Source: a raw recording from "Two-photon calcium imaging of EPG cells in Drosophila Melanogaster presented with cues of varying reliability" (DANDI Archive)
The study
The authors image EPG head-direction (compass) neurons in head-fixed Drosophila walking on an air-supported ball, with a visual stripe and/or wind as direction cues. They ask how cue reliability shapes the head-direction signal and how cues are combined and learned.

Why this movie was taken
It is one of many recordings, not chosen for what it shows. Adult female, fly 68, 60D05/GCaMP7f (brighter with calcium, a proxy for activity). A bright stripe rotates around the fly in open loop, independent of its turns; stripe speed, direction and position are not in the file. The protocerebral bridge runs across the frame; each half maps the full circle of directions. Top: fluorescence, mean of 12 planes. Bottom: same view, rise above each pixel's 20th percentile in this clip, more smoothed; leftover brain movement also shows there. 138 frames, 0 to 29.88 s, about 0.22 s apart, two volumes averaged per frame; rigid in-plane motion correction, no bleaching correction, scale not recorded, view possibly mirrored. Ball heading: within about 35° of the start until 13 s, +11° at 14 s, nearly constant at 14-15° from 15 to 20 s, 94° at 27 s (last value).

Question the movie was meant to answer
Where along the bridge is EPG activity while the stripe rotates, does it change over time, and does any change relate to the fly's turning?

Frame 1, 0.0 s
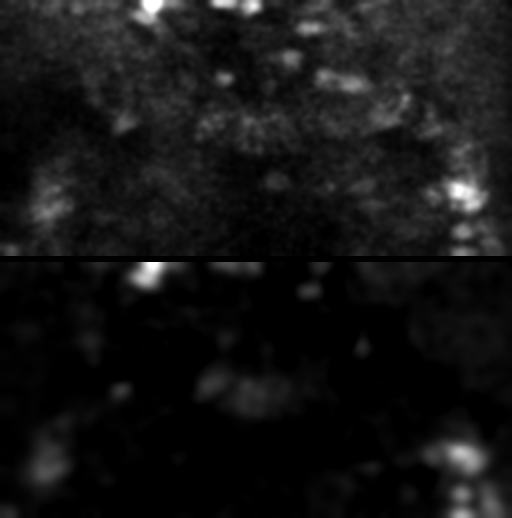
EPG neurons are the fly's compass cells. Each takes input in one wedge of the ring-shaped ellipsoid body and sends an axon to one glomerulus of the protocerebral bridge. From other work, local excitation and broad inhibition confine activity to a single bump on the ring, which visual cues anchor and self-motion signals shift as the fly turns. Because each half of the bridge carries the full circle, one bump on the ring should appear as two peaks in the bridge, about half its length apart. Here the stripe rotates regardless of the fly's turns, so vision and self-motion can disagree, and the bump could follow either, or drift.

At the start, calcium is raised at both lateral ends of the arch-shaped bridge, more strongly on one side, and more weakly around the midline, while the stretches between are quiet. This fits one bump rather than three: the outermost and innermost glomeruli of each half represent neighbouring directions, so a bump at that join lights both ends and the middle. The unequal ends may reflect depth or expression as well as activity. Compact bright spots above the bridge and beside its brighter end are probably EPG cell bodies, some of them active too. One frame cannot show what set this position.

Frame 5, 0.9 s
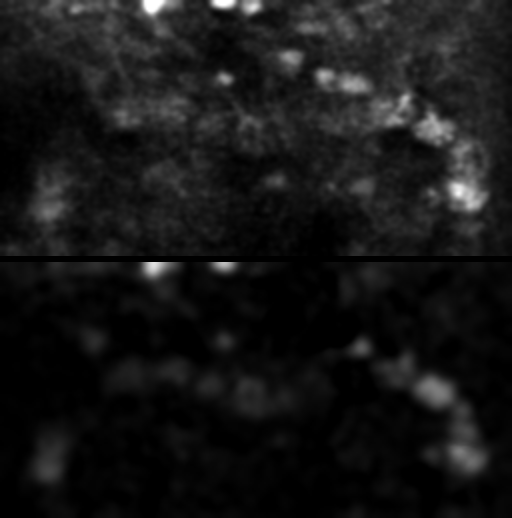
EPG activity appears to hand over to a new part of the ring rather than slide smoothly to it. On the brighter half of the bridge, calcium at the lateral end peaks at 0.2-0.4 s and then fades, while a new patch grows two to three glomeruli closer to the midline. By 0.9 s that patch is brighter than the glomerulus lying between it and the end. On the other half, midline signal weakens and faint activity appears near mid-arch. A bump pushed step by step through neighbouring wedges should light the glomerulus in between first. A second focus growing while inhibition suppresses the first fits better, although the differences are small and slow GCaMP decay also keeps the old site lit.

The two sites are roughly two glomeruli apart or a little more, about 90-130° at 45° each, and which way round the ring the activity would have gone is not resolved. The ball turns only about 8° in this second, so self-motion alone probably does not explain it. The rotating stripe could be driving the new focus, but its position is unknown.

The spots beside the brighter end vanished by 0.2 s, so brain movement, not cell-body activity, probably explains them.

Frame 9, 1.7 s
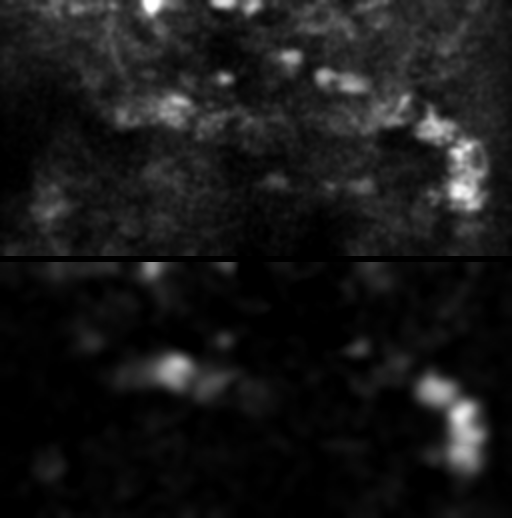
The compass activity consolidates into one clear bump, which then begins to travel. By 1.3 s each half of the bridge holds a compact peak: the second and third glomeruli from the lateral end on the brighter half, and a mid-arch patch on the other. Both lateral ends have dimmed, completing the handover that looked unfinished at 0.9 s. Such sharpening is what local excitation with broad inhibition would produce, though stronger drive from the stripe or from walking could also raise the calcium.

From 1.3 to 1.7 s the more medial active glomerulus on the brighter half fades while its lateral neighbour holds and the end relights; on the other half, the neighbour toward the midline stays bright as the mid-arch patch dims. Both peaks thus shift together, outward on the brighter half and toward the midline on the other, by about 15°. This is the first movement with a clear direction. A steadily rotating stripe could start it, but the ball turns about 21° between 1 and 2 s, so a small turn or drift remains possible.

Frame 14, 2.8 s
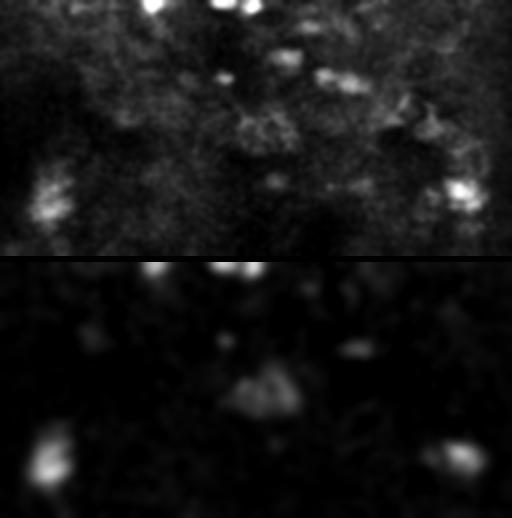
The bump keeps travelling in the direction it took at 1.3-1.7 s until it crosses the join between outermost and innermost glomeruli, then slips partway back. Between 1.7 and 2.2 s the mid-arch patch and second and third lateral glomeruli fade, while activity builds at the midline and at the previously quiet lateral end. By 2.4-2.6 s the opposite end is dark. As each half maps the whole circle, a peak running off one edge of its half re-enters at the other, so this is continuous rotation, about 115° since 1.3 s, not a jump.

At 2.8 s the vacated end relights and the midline signal weakens on that side, suggesting a backward step of about 15-20°. Both ends and the midline are now active, much as at the start. The shift was sustained over more than a second, so it was more than jitter. The rotating stripe may be driving this leg, because the ball moves by only 12° between 2 and 3 s, but turning or drift could contribute.

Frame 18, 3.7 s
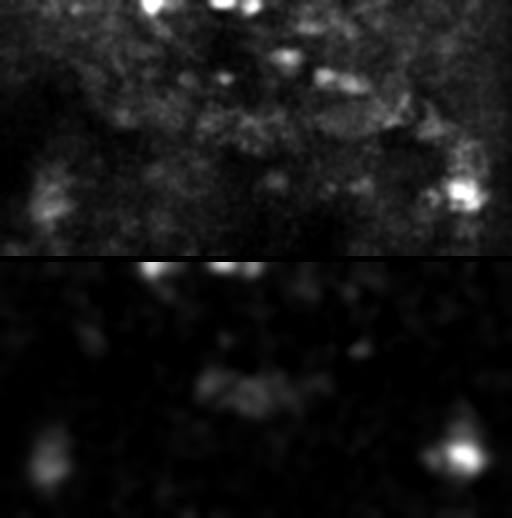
The compass bump lingers at the join, briefly broadens, and then rocks slightly back. At 3.1-3.3 s calcium rises just lateral to the midline on the brighter half, then just lateral on the other half, while both ends stay lit. The activity thus spans more directions, perhaps because competing drives weaken the hold of inhibition; slow GCaMP decay would add to the spread.

By 3.5-3.7 s one side wins. The brighter half's lateral end strengthens and its inward neighbour begins to light faintly, while its medial patch fades. On the other half the lateral end dims and activity persists beyond the midline. Both peaks therefore shift against the direction of the 1.7-2.6 s travel, by a little under one glomerulus, about 35°.

The bump has stayed within about half a glomerulus of the join since 2.2 s, so it is not smoothly following a steadily rotating stripe now. The ball swings by 12-16° per second here, so small turns might cause the rocking, as might drift; the longer stay could mean that this direction holds the bump.

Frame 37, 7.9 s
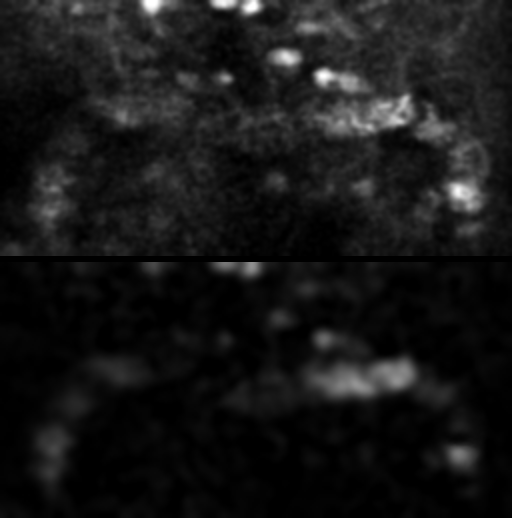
The compass bump now makes its longest one-way trip so far, most of a turn around the ring. At 4.1 s it is still at the join; by 4.4 s it sits mid-arch on the brighter half, with a fainter partner on the other, a step of about 140°. By 5.0 s both peaks have shifted the same way and strengthened, and they hold almost still until 5.7 s as two compact pairs of glomeruli. By 6.5 s activity has passed over the join to the midline and the dimmer half's lateral end; it then spreads through the brighter half's medial glomeruli and by 7.9 s is back near mid-arch, fainter and broader.

This is the direction of the 1.7-2.6 s leg, covering about 310° in the 3.5 s after 4.4 s while ball heading stays within 35°. Net turning therefore cannot explain it; the rotating stripe probably pulls the bump, though drift remains possible. The long stay at the join, the sudden step away from it and the later pause suggest loose anchoring, with the bump holding in place and then catching up. The direction of the step itself is ambiguous, though faint activity just lateral to the midline at 4.1 s hints that it went the same way.

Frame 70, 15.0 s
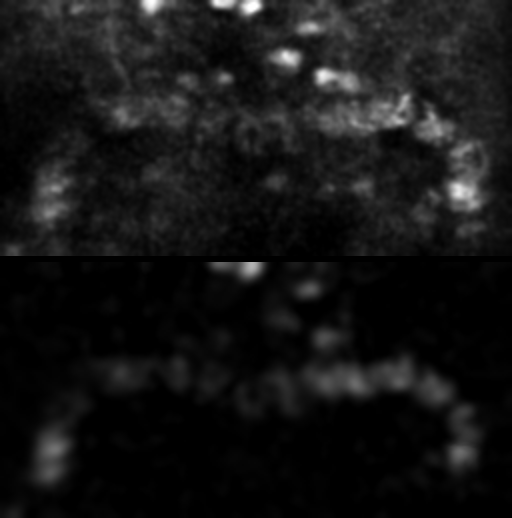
The compass network completes a lap, fades to a weak, poorly confined state, and then swings to a strong bump that is handed across the ring. From 8.3 to 8.7 s two compact peaks stand mid-arch; they pass the join by 10.0 s, again in the 1.7-2.6 s direction, while the ball hardly turns. At 11.3-11.8 s calcium is low and scattered over the midline, the medial side of the brighter half and its lateral end. From 12.2 to 13.1 s it builds into two strong peaks, with the stretches between nearly dark.

At 13.5 s most of the bridge is lit at once, and by 13.7 s only the midline and the dimmer half's lateral end remain. This is a jump of roughly 165°, with no clear sequence through the directions between, so which way it went is unresolved. It falls in the second when the fly makes its fastest turn so far, about 36°. The turn may have helped to dislodge the bump, but is far smaller than the jump. The bump then edges onto the brighter half's medial glomeruli in the usual direction.

By 15.0 s weak calcium spans most of the bridge. Glomeruli dark at 14.6 s have relit, so slow GCaMP decay alone cannot explain the spread, and the brain image is steady, so movement is unlikely to. Falling drive as the fly stops turning, with inhibition no longer selecting one direction, is a possible cause.

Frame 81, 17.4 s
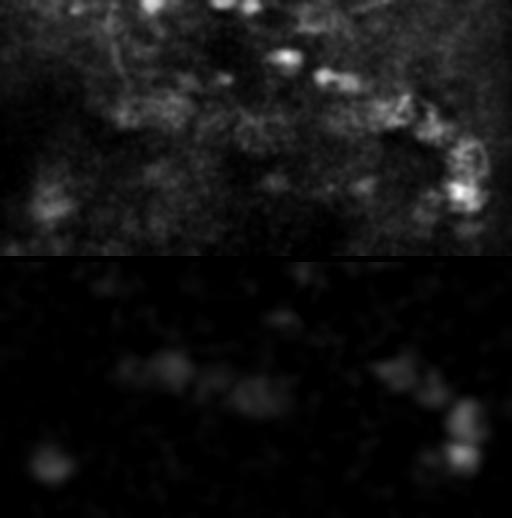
The EPG network rebuilds one strong bump from the diffuse state and then moves it around the ring, although the fly barely turns. By 15.5 s the lateral end of the dimmer half and the midline have quieted. By 15.9-16.1 s calcium is concentrated in one patch mid-arch on each half, as expected when recurrent excitation and broad inhibition select one direction. From 16.6 s the brighter half's peak moves toward its lateral end while its partner moves toward the midline, by perhaps 45-90°, again in the 1.7-2.8 s direction.

Ball heading stays at 14-15°, so turning cannot explain this travel; the stripe probably pulls the bump, though drift remains possible. The recovery also weakens my 15.0 s suggestion that loss of turning drive spread the activity. By 17.4 s, near the join, activity is weak again at both ends and the midline. The bump also weakened after crossing here at 13.7-15.0 s, so its strength may depend on where the stripe is, perhaps on how well the fly sees it.

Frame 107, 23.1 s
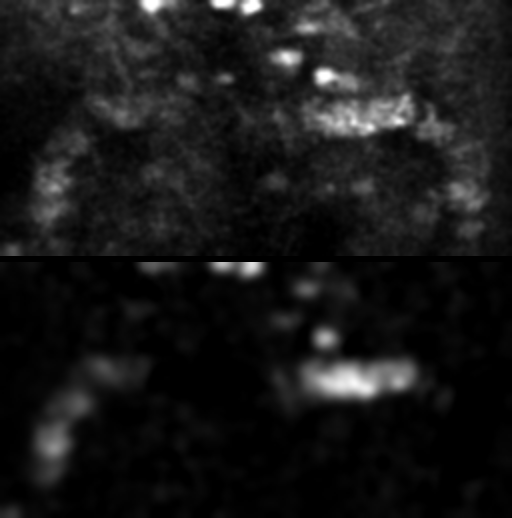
The compass network carries a faint bump past the join, loses its focus, then again pulls one bump out of weak, spread activity and takes it around most of the ring. At 17.9 s low calcium marks the midline and the dimmer half's lateral end, and by 18.8 s the brighter half's medial glomeruli. At 19.4 s it spans most of the brighter half; by 19.8 s a compact patch stands out mid-arch on each half. The peaks strengthen as they travel in the 1.7-2.6 s direction, reach the midline and the dimmer half's lateral end by 21.4 s, and nearly pause until 21.8 s. By 23.1 s a broad, strong patch fills the brighter half's medial glomeruli. This is about 260° in 3.3 s, while ball heading changes from 15° at 20 s to 39° at 22 s and back to 26° at 23 s. The stripe therefore probably pulls the bump, though turning may contribute after 20 s.

This time the bump emerges strong from the join, which weakens my 17.4 s idea that its strength depends on position. A spot above the bridge brightens in place with the medial glomeruli, as an EPG cell body would.

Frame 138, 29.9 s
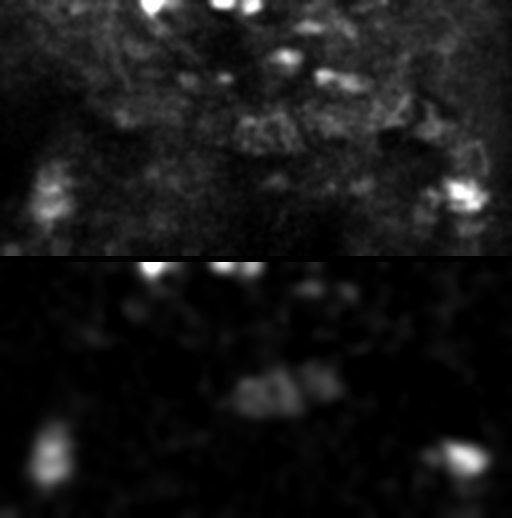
The compass bump makes almost two more laps, with a long rest at the join between them. From 23.1 s it sweeps smoothly through mid-arch to reach the join by 25.1 s, and stays there until about 26.4 s with both lateral ends and the midline active. The fly turns 36° between 25 and 26 s, yet the bump moves only about 30-40°. By 27.0 s calcium rises along the brighter half's medial and middle glomeruli while the ends are still lit, so new directions are recruited before old ones fall silent. By 27.5 s inhibition has probably settled this overlap: two strong peaks stand mid-arch and hold until 27.9 s. They then travel in the 1.7-2.6 s direction, reaching the join again by 29.0 s and lingering there to 29.9 s. From 26.2 s this is nearly a full turn in 3.7 s.

The bump also neared the join at about 13.7, 17.4, 21.4 and 25.1 s, so the spacing stays near 4 s whether or not the ball turned. This makes drift less likely and favours a steadily rotating stripe pulling a bump that sticks and slips. Ball heading ends at 27 s, so turning during most of the last lap is unknown.

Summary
EPG neurons hold the fly's heading as one calcium bump on the ellipsoid-body ring, which the bridge shows as a peak in each half (PMC9477501). At 0.0 s the bump sits at the join between outermost and innermost glomeruli. By 1.3 s activity has been handed over to mid-arch, and the bump then travels back to the join, where it rocks within about half a glomerulus from 2.2 to 4.1 s. After a sudden step at 4.1-4.4 s it circles mainly one way to 29.9 s. A glomerulus near the lateral end of the brighter half brightens eight times, near 1.3, 5.1, 8.7, 12.9, 16.2, 20.2, 24.1 and 27.9 s. The mean lap is 3.8 s, roughly 94°/s, and the early pulse fits this rhythm, so a steady drive could act from the start with the bump at times lagging and catching up. Recurrent excitation and broad inhibition probably rebuild the bump after weak states near 10-12 and 17.5-19.5 s and after the spread at 15.0 s.

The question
EPG activity visits all parts of both halves, usually as one peak per half and sometimes as a spread. It circulates with a lap near 3.8 s: compare 1.7 s (mid-arch and lateral), 7.9 s (medial side of the brighter half), 17.4 s (approaching the join) and 29.9 s (at the join). From 8 to 12 s and from 15 to 20 s ball heading is almost constant while the bump keeps moving, so turning is not needed. Two turns of similar size had different outcomes: about 36° at 13-14 s came with a jump of about 165°, but 36° at 25-26 s with only 30-40° of bump movement. Second by second, bump and ball movement are only weakly related. The roughly 80° turn from 20 to 27 s would change lap time by only about 12%, within the 3.4-4.2 s scatter, so a contribution cannot be excluded.

Other rotating-stripe recordings support an imposed rhythm. One fly shows the same period, 3.9 s, while turning over 400°, another 1.9 s, and this fly in a second recording 5.8 s, there drifting mostly the other way. A fixed internal rhythm would not change so within one fly, so stripe speed probably sets the lap. This remains inference, because stripe position is missing.

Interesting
1. Uneven travel. The bump rests at the join (2.2-4.1, 25.1-26.4, 29.0-29.9 s) and mid-arch (5.0-5.7, 27.5-27.9 s), and spends only about 7% of the clip in the quarter of the ring after it leaves the join. The same quarter is the least visited in this fly's second recording, which suggests preferred directions in the ring or a learned cue mapping, rather than uneven stripe speed alone. The smooth passage at 22-24 s shows that dim glomeruli are not the whole cause. I am fairly sure of the pauses, less sure of the cause. Align bump phase with logged stripe position across several speeds.

2. Loss of bump strength. The weakest states, near 10-12 and 17.5-19.5 s, both fall while ball heading is nearly constant, and the bump is strong in every lap after 20 s, when turning resumes. The image of the surrounding cell bodies stays steady, so brain movement is an unlikely cause. Locomotion may help to sustain the bump, but it was also strong at 16 s with no net turning, so this is a guess from few laps. Compare bump amplitude with walking speed as well as turning and stripe position.

3. Overlapping handover. At 0.9, 13.5, 15.0 and 27.0 s new glomeruli brighten while old ones stay lit, and at 13.5-13.7 s the activity crosses without lighting the directions between in sequence. This may be a jump between competing directions rather than smooth rotation. Confidence is moderate, because GCaMP decays slowly and frames are 0.22 s apart. Faster voltage or calcium imaging of the ellipsoid body, with weakened inhibition, would test it.

